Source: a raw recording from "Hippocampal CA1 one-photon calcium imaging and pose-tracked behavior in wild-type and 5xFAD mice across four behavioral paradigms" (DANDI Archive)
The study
The authors image dorsal hippocampal CA1 in freely moving wild-type and 5xFAD (Alzheimer's model) mice, in open fields or a contextual fear task, some given saline and some the NMDA-receptor blocker MK-801. The collection is for asking how CA1 cells represent place, movement, objects and context across days, genotypes and treatments.

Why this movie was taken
It is one of many routine sessions, not chosen for its content. The 11-month-old male 5xFAD mouse explored the chamber, got a footshock there 7 days later followed by saline (control), and is back after another 7 days; no shock or injection today. GCaMP6s (AAV, CAG promoter) brightens as calcium rises in active neurons, seen by one-photon miniscope through a GRIN lens. Left: fluorescence, fixed contrast. Right: local dF/F above each pixel's 30th percentile, diffuse background removed, black 0 to white +16.7%; field-wide changes show only on the left. The 178 frames each average 10 raw frames (about 0.34 s apart), covering 59.43 s from 8 s into the session, so fast events are blurred. Motion-corrected; bleaching not corrected. Pixels 2.5 µm; the view may be rotated or mirrored. Behaviour was scored from a separate camera, not shown.

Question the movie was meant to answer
Which CA1 cells are active, where and when, during re-exposure to the chamber, and does activity relate to movement or freezing?

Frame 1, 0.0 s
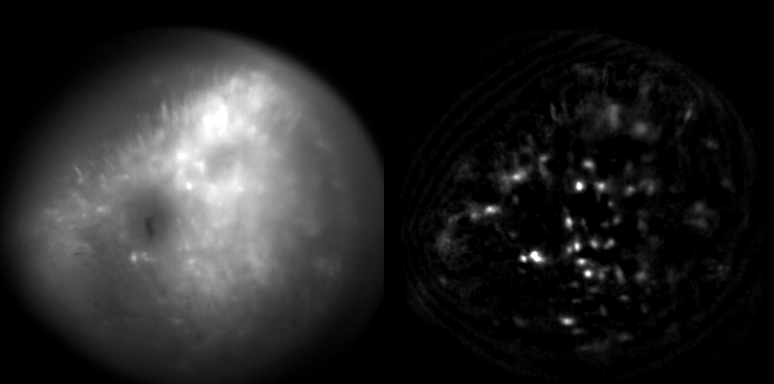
Dorsal CA1 is a packed sheet of pyramidal neurons that turns input from CA3 and entorhinal cortex into sparse output. In healthy CA1, many of these cells fire only in particular parts of an environment, so a changing subset represents the place and context. Spikes open voltage-gated calcium channels, and GCaMP6s reports the calcium that enters. It decays over a second or more, so a bright cell may have fired slightly earlier. The CAG promoter is not neuron-specific, so some signals could come from interneurons or glia. At 11 months, 5xFAD mice typically carry heavy amyloid, and other work links this to hyperactive and silent neurons, but plaques are not labelled here. The session asks which cells become active when the mouse returns to the chamber where it was shocked a week ago.

At this moment a scattered minority of cells already holds raised calcium. Compact, soma-sized signals stand out across the central field, and the strongest, probably two or more adjoining cells, lies beside the dark, probably vascular, shadow. Elongated signals along one flank are probably dendrites or obliquely viewed somata. The broad raw glow mixes out-of-focus cells and neuropil with uneven expression, so it does not measure firing. One frame cannot link this activity to movement or freezing.

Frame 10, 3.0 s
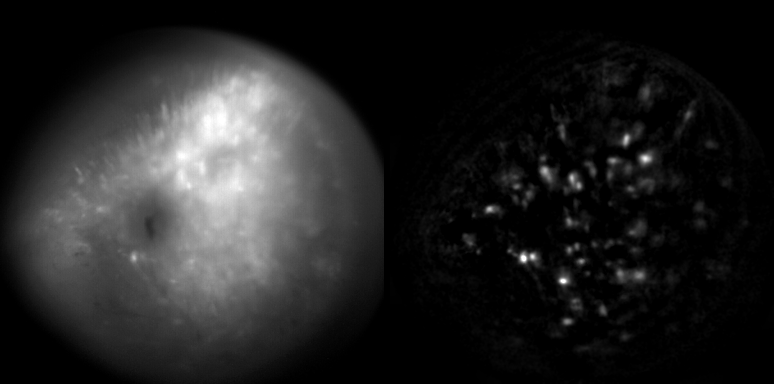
CA1 is passing activity from one small group of cells to another within three seconds, while the separately scored behaviour has the mouse freezing from 0.3 to 2.0 s and again from 2.8 s. A cell in the upper central field brightens by 0.3 s; a nearby one and one on the flank beyond the vascular shadow join by 0.7 s, and all fade over the next two seconds. Fast rise and slow decay fit brief spike bursts followed by calcium clearance and GCaMP6s unbinding, so the fading cells have probably already slowed or stopped firing. Raw fluorescence of the whole field also falls about 6% by 2.0 s, perhaps as neuropil quietens, though blood volume or light coupling could contribute.

By 2.7 to 3.0 s, as a short break in freezing ends, other cells take over: several on the opposite side of the central field brighten, and one below the shadow lights up within about 0.3 s. The cluster beside the shadow stays active, but its members trade brightness, supporting separate neighbouring cells. A thin process becomes visible running away from it, probably a dendrite carrying calcium, though an axon or other process is possible.

The second group could respond to the movement itself, to arousal or to a new position; without the mouse's position these cannot be separated.

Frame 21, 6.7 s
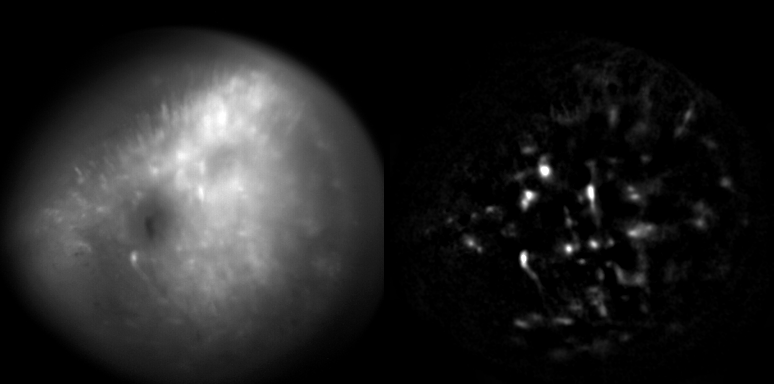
CA1 turns over its active cells, then brings back the group that was active at the start, and two cells now carry strong calcium signals into their processes. By 3.7 s two close cells in the central field and one on the flank beyond the shadow have brightened together. The central pair then dims over about two seconds, consistent with a short burst followed by calcium clearance.

Around 6.0 s, about a second after scored freezing ends at 5.1 s, the upper central cell that fired at 0.3 s flares again at the same spot, and its neighbour, the flank cell and central cells active at 0.7 s return with it. Such repetition fits an ensemble sharing an input, perhaps for a position, heading or movement. The cell beside the shadow brightens along with its tapering process, while its former partner has faded. Joint brightening of soma and process supports the dendrite reading, probably from back-propagating spikes opening dendritic calcium channels. By 6.7 s a different central cell lights up with processes at both ends. The two cells' processes point in different directions, arguing against motion smear.

Because pyramidal apical dendrites usually run steeply below this layer, such in-plane processes could belong to interneurons, or to pyramidal cells seen obliquely.

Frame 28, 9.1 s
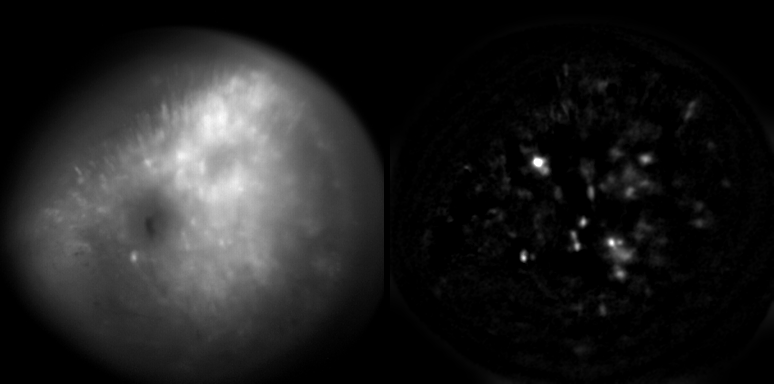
CA1 activity narrows to fewer cells as earlier responses run down and a new burst begins. The cell with two opposed processes dims steadily from about 7.4 s, and many weaker signals fade too, as expected if firing slows and calcium is cleared. The cell beside the vascular shadow keeps a bright soma, but its process has almost vanished by 9.1 s. Thin dendrites have more membrane per volume and often clear calcium faster, though a weak process could also just sink below visibility or out of focus.

Between 8.1 and 8.4 s, a cell in the upper central field brightens abruptly and stays bright. It sits directly beside the one that flared at 6.0 s, which remains visible as a dimmer neighbour, so this is probably a second cell. Its steep rise suggests a strong spike burst. By 9.1 s several small central cells have also brightened. Such neighbours need not share a place preference, since CA1 place fields show little or only weak anatomical clustering.

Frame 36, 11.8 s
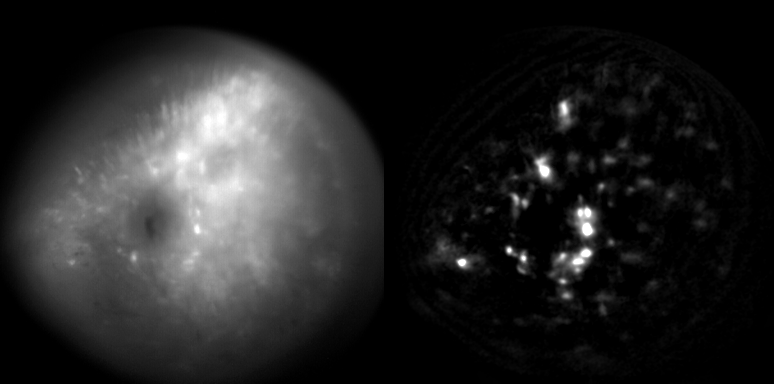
CA1 switches from fading, scattered activity to a nearly synchronous recruitment of many cells. Until about 10.7 s most earlier signals run down while the mouse is scored as freezing (8.3 to 10.5 s), including the upper central cell lit at 8.4 s, whose slow dimming fits calcium clearance after its burst. Near the vascular shadow, fine beaded signals appear beside the persistently active cell, either calcium returning to a thin process or small neighbouring structures.

The recruitment follows a break in freezing, from 10.5 to 11.5 s. By 11.4 s one central cell flares. By 11.8 s an adjoining pair, a cluster below it, a cell at the upper edge and one on the far flank have joined. The upper central flare now sits on the dimmer neighbour, so the cell active at 0.3 and 6.0 s has fired again, supporting two separate cells. Raw fluorescence of the whole field climbs about 9% over the same two seconds, so neuropil may be rising too, unless blood flow or light coupling changes with the movement.

Shared excitatory drive could recruit such scattered cells. The timing favours a movement, arousal or position signal over a sharp-wave ripple during deep stillness, but does not exclude a ripple as freezing resumes. Frame averaging hides their order, and without a wild-type comparison this cannot be called 5xFAD hyperactivity.

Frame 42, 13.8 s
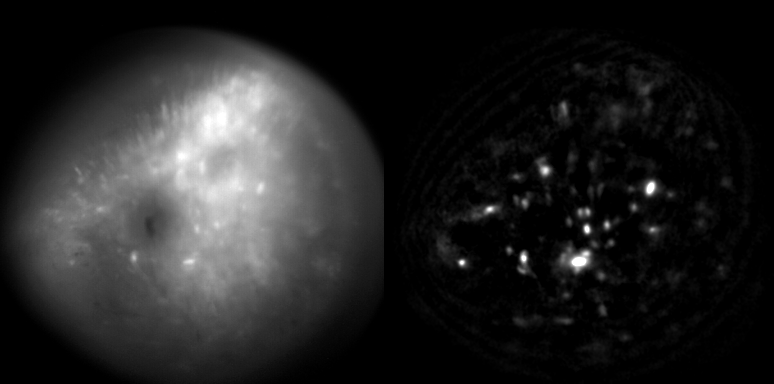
CA1's joint recruitment peaks at 12.1 s, then breaks up as its members follow different courses while the mouse is scored as freezing again until 13.1 s. The adjoining central pair, the upper central cell and the upper-edge cell dim over the next 1.7 s, as expected when firing slows and calcium is cleared. In the cluster below them, one cell comes to dominate. Its raw signal over its surroundings peaks at 12.4 s and has lost only about a quarter by 13.8 s, while the pair has lost about three quarters, so this cell probably began with a larger calcium load or kept firing longer.

New cells keep joining. One on the side of the central field away from the vascular shadow rises from 12.1 to 12.4 s and then declines slowly, also by about a quarter, and smaller neighbours follow it. By 13.4 s an elongated cell or process on the flank beyond the shadow brightens too.

Recruitment has thus spread over at least a second, too long for a single sharp-wave ripple, which typically lasts about 0.1 s. Several ripples remain possible, as does a response to the preceding movement that outlasts it because calcium clears slowly.

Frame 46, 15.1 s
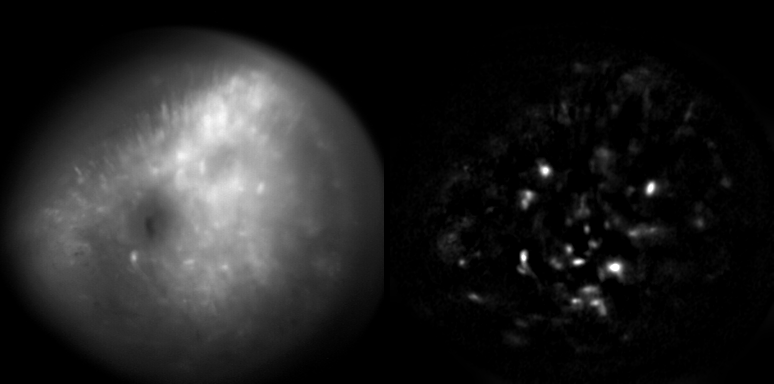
CA1 winds down the joint recruitment and brings back an earlier ensemble during a break in freezing (13.1 to 14.3 s). The dominant cell of the central cluster keeps dimming, in raw fluorescence too, so it has probably stopped or slowed firing and is clearing calcium. The elongated signal beyond the vascular shadow also fades, while the cell on the far side of the central field dims only slightly.

Above the shadow, the upper central cell that had fired at 11.4 s flares again by 14.1 s with a short, process-like signal. The soma stays bright while that signal fades, again fitting faster clearance in thin dendrites. Its neighbour and central cells that fired with it at 0.7 and 6 s rise together with it, so the same group has now appeared three times. A group below the cluster also appears by 14.1 s and persists.

A faint winding process appears near the cluster by 14.4 s, and a cell at its end flares by 15.1 s as the process disappears. Dendritic calcium preceding somatic spiking is one possibility, but the process could belong to another neuron or an astrocyte.

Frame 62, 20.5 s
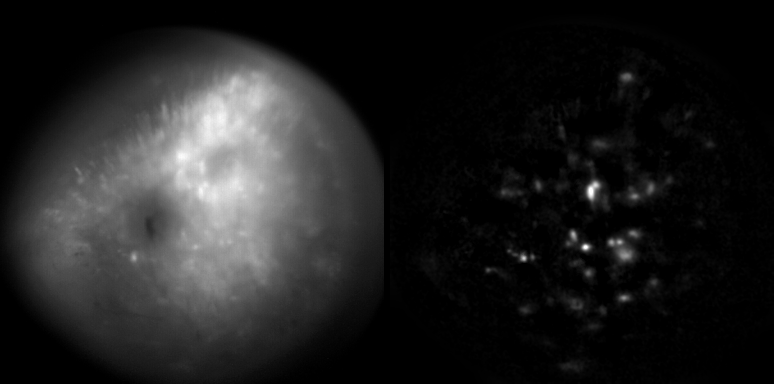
CA1 lets its previous active group run down, then recruits a different set one after another, during freezing bouts broken only briefly. The cell that flared at the end of the winding process dims steadily and is nearly gone by 17.8 s. The cell above the vascular shadow fades too, consistent with calcium clearance as firing slows.

Between 16.8 and 17.8 s the central cell that showed processes at both ends at 6.7 s flares again, in raw fluorescence too, with the same opposed processes, probably dendrites filled by a strong burst. Its processes weaken before its soma. By 20.5 s it brightens again as an adjoining cell lights up against it. A cell near the upper edge lights up by 19.5 s, and several central cells by 20.5 s, one so diffuse that it probably lies out of focus.

Beside the shadow, the persistently active cell loses its trailing process and, after 19 s, much of its own signal, while a row of beads flanking its soma appears by 16.8 s, weakens, then returns. These could be varicose interneuron dendrites or, more speculatively, swollen plaque-associated neurites.

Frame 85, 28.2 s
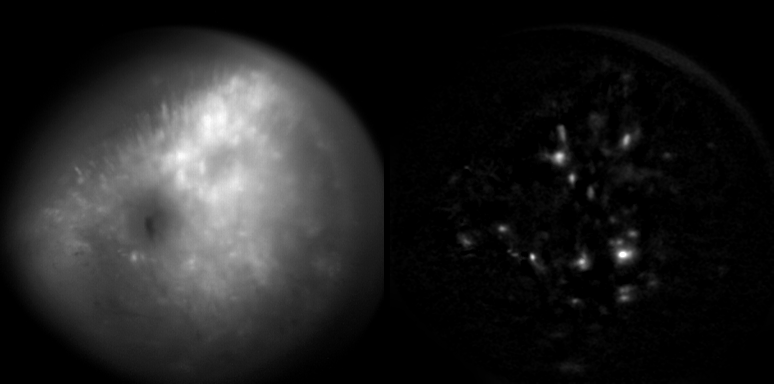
CA1 reactivates one central cell, switches on another that stays lit for seconds, then recruits a scattered group after a break in freezing. The central cell with two opposed processes dims by 21.8 s, then flares again by 23.2 s, in raw fluorescence too, probably from another spike burst. Its neighbour brightens by 24.2 s, and both are dim by 25.5 s.

An upper central cell toward the vascular shadow rises between 21.2 and 21.8 s and barely dims by 28.2 s, so it is probably firing steadily or keeping its calcium raised. A bent process spans the gap between it and the two-process cell at 23.2 to 24.2 s. Its calcium rises and falls with that cell, so it is probably that cell's dendrite; proximity does not show a synapse.

Many cells join from 24.5 to 25.5 s, after freezing pauses from 23.9 to 24.5 s. Among them are cells high in the field that last rose together near 3.0 s, hinting at a second recurring group, though the lens rim brightens too and some focus change may contribute. A strong signal also emerges where the diffuse cell lay at 20.5 s. Its compact core weakens the out-of-focus reading, unless two cells overlap.

The persistently active cell beside the shadow has faded by 26.9 s; by 28.2 s the structure next to it is brighter, showing they signal separately.

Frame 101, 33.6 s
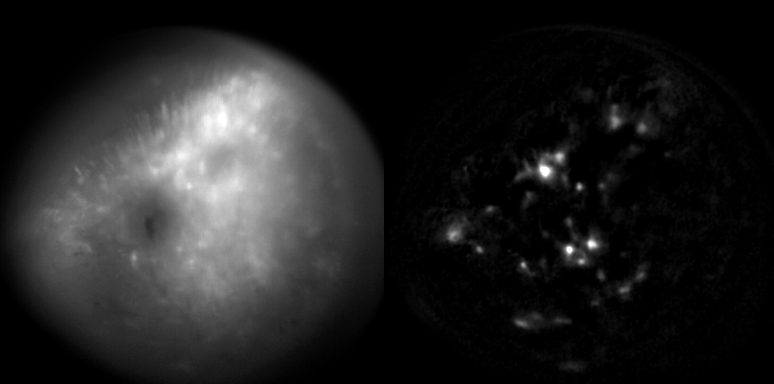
CA1 quietens through the rest of a long freezing bout, then recruits a scattered set of cells when the mouse breaks it. Freezing is scored from 26.1 to 32.7 s. As it continues, brightly active area falls from about 1.2% of the view at 28.2 s to 0.4% at 32.6 s, and raw fluorescence of the whole field drops about 5%. The strong central signal that emerged by 25.5 s decays until it is nearly gone by 30.9 s, consistent with calcium clearance. Three cells lying in a line still light up at 30 to 31 s and largely fade a second later, so brief firing continues without movement.

The upper central cell lit since 21.8 s stays almost constant throughout, so it must keep firing or hold calcium unusually long. Sustained calcium is one feature reported in amyloid-model mice, but a normal cell or interneuron could do the same.

Freezing pauses from 32.7 to 33.4 s, and by 33.6 s active area has risen fivefold. The cell touching the steady one flares with branching processes, probably dendrites; it is the upper central cell that fired at 0.3, 6.0, 11.4 and 14.1 s. A central pair, a flank cell and upper-edge cells join, several of them its earlier partners. The steady cell has not shifted, arguing against sideways motion. Movement, arousal or position could supply the shared drive.

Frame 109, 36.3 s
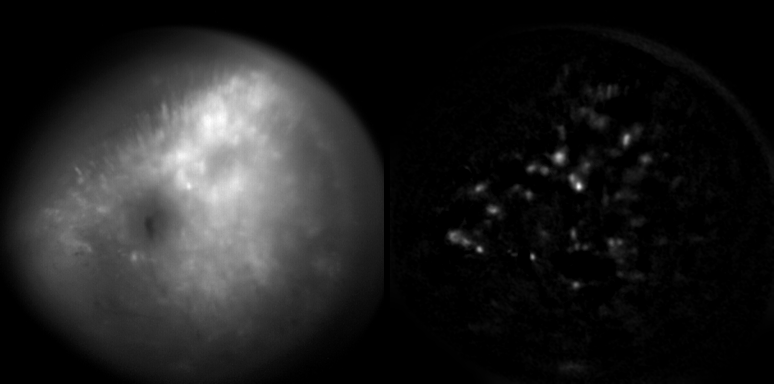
CA1 prolongs the recruitment by passing activity between scattered cells, then brings in a different group at the next break in freezing. A small flank cell flares first, within about 0.3 s by 33.9 s, with a thin bridge toward its diffuse neighbour. A central cell toward the vascular shadow from the steady cell brightens then too. By 34.6 s a small central cell on the steady cell's other side, already active at 33.2 s, and one below the fading central pair flare; the former also rises in raw fluorescence and gains an adjoining partner by 35.3 s.

The upper central flare's branches are gone by 34.6 s while its soma is still bright, again fitting faster dendritic clearance. The steady cell outlasts it, extending its apparent activity to over 14 s.

Freezing breaks again from 34.7 to 35.2 s. By 35.6 s cells high in the field that rose together near 3.0 and 24.8 s return, while the upper central cell keeps fading, so two successive movements recruit different groups. Beside the shadow, beads and a fan-like process appear by 35.3 s and mostly fade by 36.3 s, consistent with brief calcium entry into fine processes. The lens rim brightens with this second group, so a small tilt or focus change may add to its weaker signals, but its cells rise fast and decay slowly, as calcium does.

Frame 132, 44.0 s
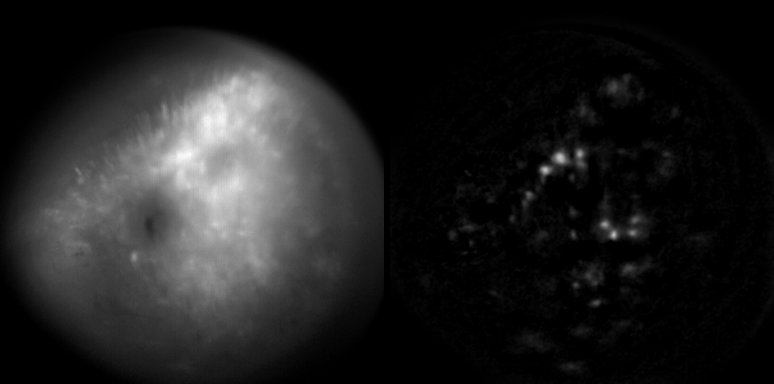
CA1 now alternates its two groups at successive breaks in freezing while one cell stays active. Cells grouped with the upper central cell rise weakly at 37.6 s, the second group returns at 40.3 s, and at 42.3 s the upper central cell touching the steady one gives the strongest response of this interval; each follows a pause in scored freezing. An alternation of two positions, headings or head turns would produce this, and many CA1 cells are tuned to heading relative to a point in the enclosure (PMC6536526). The lens rim brightens more with the second group, so tilt or focus may also alternate.

The small central cell that flared at 34.6 s strengthens by 37.3 s, in raw fluorescence too, probably from renewed firing. It then fades while its adjoining partner dominates by 40.3 s, and both are dim by 42.6 s, supporting two separate cells. A cell lower in the central field flares again by 41.0 s, and others near it join by 42.6 s. By 44.0 s a tight group lights up on the far side of the central field from the vascular shadow.

The steady cell outlasts them all, about 22 s so far, losing only about a fifth of its raw contrast without separate peaks. Other cells halve in one to three seconds. This smooth course favours steady firing, perhaps by an interneuron, or slowly cleared calcium over a series of bursts.

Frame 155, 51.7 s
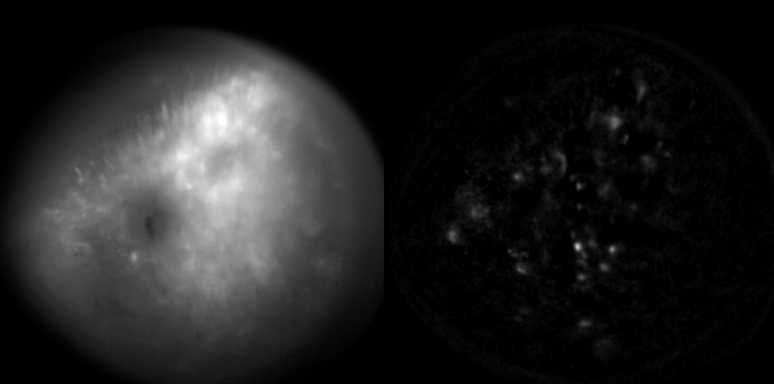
CA1 keeps alternating its two groups while two lower central cells take over the strongest firing. The tight group lit at 44.0 s is largely gone by 45.3 s. The group seen at 35.6 and 40.3 s returns at 45.0 s, after freezing pauses at 44.1 s. Two lower central cells then flare together between 45.3 and 46.0 s. One peaks at 46.0 s and decays; the other dips, flares to its highest at 47.7 s and rises again more weakly near 50.7 s, in raw fluorescence too, so it fires in at least three episodes.

The recurring upper central cell fires between these flares, peaking near 47.3 s after the pause at 46.3 s. By 49.0 s the small central cell last strong at 37.3 s flares again, and its neighbour is more visible as it dims by 50.4 s. The second group appears once more at 49.7 s. Each group thus returns at every other pause, as expected if the mouse alternates between two places, headings or postures.

The upper central cluster has faded to a curved trace by 51.7 s, and the steady cell has lost about three quarters of its raw contrast, so its long activity is ending.

The lens rim brightens more with the second group, at 45.3 and 50.4 s, so a recurring tilt or focus shift may contribute, though the fast rises and slow decays still look like calcium.

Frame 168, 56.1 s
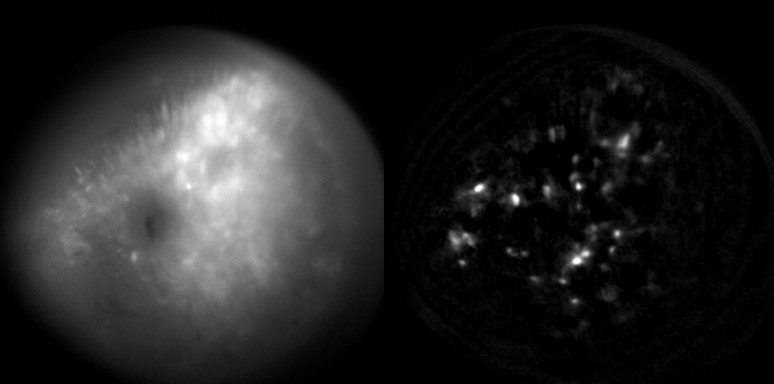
CA1 goes from a lull into scattered recruitment during a break in freezing (51.3 to 52.3 s), passes firing through three upper central cells, then spreads it to the flank and lower centre. By 52.4 s the recurring upper central cell flares beside the fading curved trace, with a tapering process toward the flank, and central partners that fired with it at 33.9 s return. The process weakens by 53.1 s while the soma stays bright, again fitting a burst that fills a dendrite with calcium that clears faster there. A neighbour brightens by 52.7 to 53.1 s as the first cell begins to dim. The small central cell that fired at 49.0 s flares again by 54.7 s, in raw fluorescence too, and slowly declines.

A flank cell beyond the vascular shadow outlasts this relay, staying bright from 52.4 to 54.7 s, probably through repeated firing; it last fired strongly with the same group at 0.7 s.

After the next break (54.8 to 55.7 s) the other group returns by 55.7 s. Another flank cell lights up by 55.4 s; by 56.1 s a cell near the shadow and a lower central group join. The alternation at successive breaks suits changing place, heading or posture better than one repeated sequence. The lens rim brightens again, so a focus shift may add to the weaker late signals.

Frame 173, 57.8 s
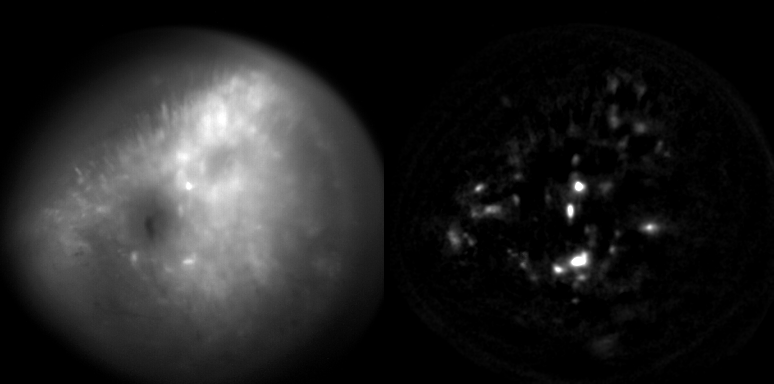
CA1 concentrates its activity into a few strongly firing cells as the scattered flank recruitment runs down, while the mouse is scored as freezing again (55.7 to 57.2 s). Within about 0.3 s, by 56.4 s, an oval cell near the vascular shadow flares from darkness, the lower central group intensifies, and a cell on the far side of the central field lights up with an elongated halo, probably a dendrite or out-of-focus soma. The lower central group's main cell is the one that dominated the recruitment at 12.4 s, silent or weak in between. Such joint onset across separated cells suggests shared input, though averaging hides their exact order.

Recruitment then continues: a neighbour of the lower central group joins by 57.1 s, and the small central cell that flared at 54.7 s, fading until then, flares again by 57.8 s, in raw fluorescence too. Meanwhile other upper central cells and the flank cells fade, consistent with calcium clearance.

The lens rim dims sharply after 56.8 s while the lower central group and oval cell decline only gradually in raw fluorescence, as calcium does, so a focus shift is an unlikely explanation for their sustained signals. Because they start about a second after freezing resumes being scored near 55.7 s, they may reflect the movement just before it or internally generated firing.

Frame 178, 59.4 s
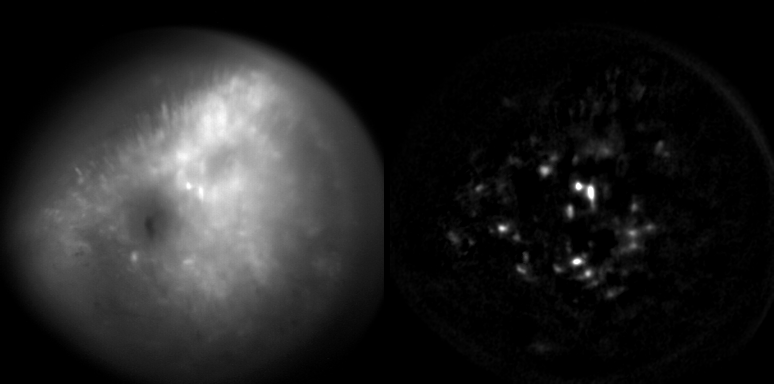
CA1 ends the recording by handing activity from its strongest firing cells to others that have fired before, without falling silent. The oval cell and the lower central group dim progressively, as expected when firing slows and calcium is cleared, while the small central cell stays bright. Above the vascular shadow, the recurring upper central cell begins rising by 58.1 s, peaks around 58.4 to 58.8 s, then fades, consistent with a short burst. This is its ninth burst of the minute, and it again follows a break in freezing (57.2 to 57.8 s) with several of its usual partners. A chain of weaker cells below the lower central group follows a similar course.

The sharpest change comes between 58.8 and 59.1 s, when the elongated two-process cell that fired at 6.7, 17.5 and 23.2 s flares beside the small central cell, in raw fluorescence too, with a tapering process that is probably a dendrite. Its neighbour was active well before it, so adjacent cells again keep their own timing. By 59.4 s a cell on the flank side of the shadow has strengthened, and faint signals gather on the far side of the central field, though the brighter lens rim leaves a focus contribution possible there.

The burst after the break links activity to movement in time, but without position or heading it cannot be assigned to either.

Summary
CA1 neurons turn CA3 and entorhinal input into sparse spiking; each burst lets in calcium, which GCaMP6s reports with a fast rise and a decay over seconds. Throughout the minute a scattered minority of cells was active, and activity kept passing among them. Raw fluorescence of the whole field also rose and fell by several per cent, over a total range of 13%. The largest recruitments began near 11.4, 33.2, 52.0 and 56.1 s, each during or soon after a break in scored freezing, and the quietest moment for firing (32.6 s) ended the longest freeze. The same cells were used again and again: one upper central cell fired nine bursts (0.3, 6.0, 11.4, 14.1, 33.6, 42.3, 47.3, 52.4 and 58.4 s), several of them with the same partners. Two cells outlasted single bursts: one beside the vascular shadow until about 20 s, fading by 26.9 s, and an upper central one from 21.2 to about 50 s. Thin processes brightened with some somata and usually faded first, as expected for dendrites.

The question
Partly. Active cells lay mainly in the central field, its upper cluster and around the vascular shadow. Scored freezing fills 72% of the clip. Calcium onsets were about twice as frequent during and just after its breaks (about 6 against 3 per second across 88 sites), more than time-shifted versions of the same data gave, and whole-field fluorescence rose about 0.7 s after movement. Firing did not stop in freezing: three cells lit near 30 s, deep in the longest bout. So activity does relate to movement here. In head-fixed mice, CA1 place cells still encode location when immobile, and some fire more at brief arousals (PMC13400744). Movement, arousal and position cannot be separated, and blood flow, light coupling or focus may add to whole-field changes. These also followed movement in this mouse's earlier session and one other mouse, but not clearly in a wild-type one. One clip cannot show place coding, fear memory or a 5xFAD effect, and cell type is unproven.

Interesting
1. From 33 to 58 s two groups of cells alternated at eleven successive breaks in freezing, one led by the upper central cell (33.9, 42.6, 47.3, 52.4 s), the other by cells higher in the field (35.6, 40.3, 45.0, 49.7 s). The groups were defined from the first 30 s, so the later alternation was not built in. The mouse may have turned between two headings or places, to which CA1 cells are tuned (PMC6536526). Fairly sure of the alternation, unsure of the cause: the lens rim brightens more with the second group, so posture-linked focus is a rival, though sideways shift is under 0.5 µm. Test with tracked head direction and a calcium-insensitive marker.

2. One upper central cell switched on within about 0.6 s at 21.2 s and lost only about a fifth of its raw contrast by 44 s, without separate peaks, while other cells halved in one to three seconds. It may be a steadily firing interneuron, a place cell whose animal lingered, or a neuron with disturbed calcium control. Persistence is sure; cause unknown. Test with cell-type labelling, spike recording and wild-type comparison.

3. Beads and fine processes beside the vascular shadow appeared and faded repeatedly (11.8, 16.8, 35.3 s). They could be varicose dendrites or, speculatively, plaque-associated swollen neurites. Low confidence. Test with two-photon imaging and amyloid and vessel labels at the same site.

